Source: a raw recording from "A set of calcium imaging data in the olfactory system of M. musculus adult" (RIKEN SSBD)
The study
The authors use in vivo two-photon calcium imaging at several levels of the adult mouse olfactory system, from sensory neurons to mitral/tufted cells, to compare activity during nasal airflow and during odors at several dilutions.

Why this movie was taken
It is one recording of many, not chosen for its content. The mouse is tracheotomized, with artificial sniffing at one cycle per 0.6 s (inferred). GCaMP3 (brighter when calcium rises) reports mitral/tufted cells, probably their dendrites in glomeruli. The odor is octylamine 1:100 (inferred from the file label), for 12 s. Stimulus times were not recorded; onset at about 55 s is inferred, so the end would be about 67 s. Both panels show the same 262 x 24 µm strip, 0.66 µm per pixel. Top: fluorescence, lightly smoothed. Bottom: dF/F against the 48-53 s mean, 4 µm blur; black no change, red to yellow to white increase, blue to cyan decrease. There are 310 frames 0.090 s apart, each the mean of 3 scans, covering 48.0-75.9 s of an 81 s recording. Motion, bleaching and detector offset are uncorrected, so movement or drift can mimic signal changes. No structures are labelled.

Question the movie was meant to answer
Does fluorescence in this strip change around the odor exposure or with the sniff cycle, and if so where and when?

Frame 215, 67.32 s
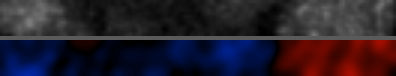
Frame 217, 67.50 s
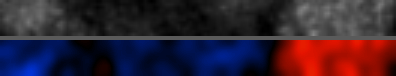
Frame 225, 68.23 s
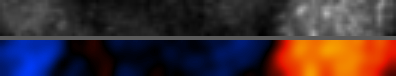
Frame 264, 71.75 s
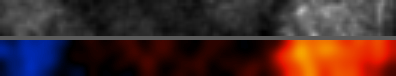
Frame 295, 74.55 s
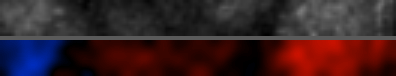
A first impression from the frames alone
After fading almost to baseline during odor, the far tufts show a second calcium rise near odor offset that lasts about nine seconds. The frames show little far-patch elevation by 65.5-67.05 s. A climb then starts by 67.3 s, reaches about 65% near 68.9 s and is still above the pre-odor mean at 75.90 s. The notes say three other exposures repeat it. Adaptation alone predicts a quiet offset. A unifying guess is that high octylamine concentration drives these sensory neurons into spike failure or depolarization block, a known effect of strong stimulation. The response would then collapse under odor and return as concentration falls. Pulses late in each sniff could be the same relief on a shorter time scale. Release from presynaptic inhibition is a rival.

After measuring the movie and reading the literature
Odor patch fades, then reactivates when odor stops
In a mouse olfactory bulb, one patch of output-neuron processes responds strongly to octylamine, fades almost to its starting level while the odor is presumed still on, and brightens again for at least nine seconds from about when the odor should stop, in four of four recordings of this one site; the cause is untested.

The cause cannot be tested with this material: there is no weaker dilution, no sensory-axon imaging of this patch and no odor trace. What can be tested is the observation, and it holds in 4 of 4 recordings, all of one patch at one site with one odor.

The far patch, a glomerulus-sized area of mitral/tufted processes (inferred), rises about 100% when octylamine presumably arrives near 55 s. By 65.5-67 s it is within 4% of baseline in every movie. It then climbs from about 67 s, to 50-59% at 68.5-70 s, and is still up when the excerpt ends. 'About nine seconds' should read 'at least nine'. No pre-odor excursion comes near this size.

Could processing have made it? Averaging three scans, blurring, and normalizing to 48-53 s change amplitude and smooth time, but cannot create a collapse and return. The unknown black level makes percentages uncertain, and the excerpt hides the end. Lateral movement is small, with no step at 67 s. Depth movement is not measurable; the opposite change in the near patch excludes a global brightness change but not a tilt, though that patch also loses its sniff pulses. The rebound involves broadly the same structures as the odor response, but with resting anatomy removed the match drops from 0.88 to 0.68, and to 0.51 at fine scale, so I do not claim identical tufts.

My reading is that excitation was masked late in the odor and released as the odor fell. The mask may be in the nose: a study of mitral/tufted glomerular signals attributes habituation mainly to peripheral input (PMC4585128). It may be bulbar inhibition, which the neighboring suppression fits. Some results count against simple forms. Sniff pulses persist in the far patch at its lowest point, so input is not wholly blocked. Their lag grows from 0.11-0.14 s to 0.27-0.31 s during odor and is 0.30-0.38 s afterwards, never returning to its early value, which disfavors relief of block sniff by sniff. In one movie the far rise precedes the near fall, which weakens inhibition by the near patch. A slowly clearing odor tail or a change of flow strength remains possible, because sniff amplitude in the middle region is reduced around offset.

Post-odor responses in mitral/tufted glomeruli are published (PMC13066794). There, ON and OFF glomeruli are nearly separate sets; what remains here is one patch that is ON, silenced and then OFF. The source paper was not found and may plot these traces. Decisive tests are weaker dilutions, sensory-axon calcium in this patch and a measured odor trace.

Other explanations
1. Second odor pulse, valve transient or slow odor tail (about 20%). For: no stimulus trace; a sticky amine may clear slowly (inference); the rebound is mostly tonic. Against: the near patch, also excited by this odor, falls below baseline instead of responding again; a tail alone does not explain the collapse.
2. Intrinsic mitral/tufted rebound, or cortical/neuromodulatory OFF drive (about 10%). For: OFF excitation in M/T glomerular dendrites is published (PMC13066794). Against: far mean is at baseline, not suppressed, before it rises.
3. Sniff or airflow change at 67 s (under 5%). Against: mid rhythm keeps its clock. Not excluded: a change of flow strength. Mid pulse amplitude is about 0.12-0.15 before odor, 0.04-0.06 late in odor, 0.05-0.08 at 67.5-69.5 s, recovering later.
4. Motion, focus, bleaching, display, splice (under 5%). Against: no lateral step, no repeated frames, 4 of 4 repeats. A depth tilt could in principle move two patches in opposite directions; near losing its sniff pulses from 67 s (0.09-0.13 to 0.03 or less) argues for physiology.

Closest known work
Nearest: PMC13066794 (opened): mouse M/T glomerular dendrites, 5 s odors, persistent OFF responses anticorrelated with ON; ON and OFF ensembles nearly mutually exclusive. Same: excitation of glomeruli after odor, suppression of ON glomeruli (our near patch). Different, and what is left as new: one patch that is strongly ON, collapses, then is strongly OFF, with a sniff lag that lengthens through the offset. One patch cannot dispute their population result.
PMC4219419 (opened): occasional mitral off-responses.
PMC3578271 (opened): juxtaglomerular OFF responses tied to stimulus end; different cells.
PMC4585128 (opened): 30 s odor habituation in GCaMP2 M/T glomeruli, attributed mainly to peripheral input, citing Lecoq 2009 for high concentration; no rebound in passages read. Lecoq 2009, PMC6666444: tried, not in the open collection.
PMC8059884 (opened): varied glutamate time courses on MT dendrites; no rebound in passages read.
PMC6397952 (opened): M/T cells signalling concentration decrements, in spikes.
PMC9925048 (opened): locust receptor neurons with offset responses.
PMC4208450 (opened): 23% of retronasal glomerular concentration profiles tuned.
PMC5719977, PMC8474650, PMC6056506 (opened): no match to the search words. PMC9352350 (opened): matches, none on a rebound.

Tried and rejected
Lateral movement, splice or saturation as the cause: rejected. Depth movement: not measurable. Separate tufts for ON and OFF: not supported at coarse scale, but not excluded at fine scale once anatomy is removed; my earlier 0.88 overstated this. Phase reset at odor offset: looked for and not found; the same fit detects the lag growth during odor. Steady drift throughout: not claimed, since after offset the lag fluctuates (main 0.37, 0.32, 0.36 s). The far patch's pre-odor phase is unusable because it hardly pulses then. One search failed, quota used up.

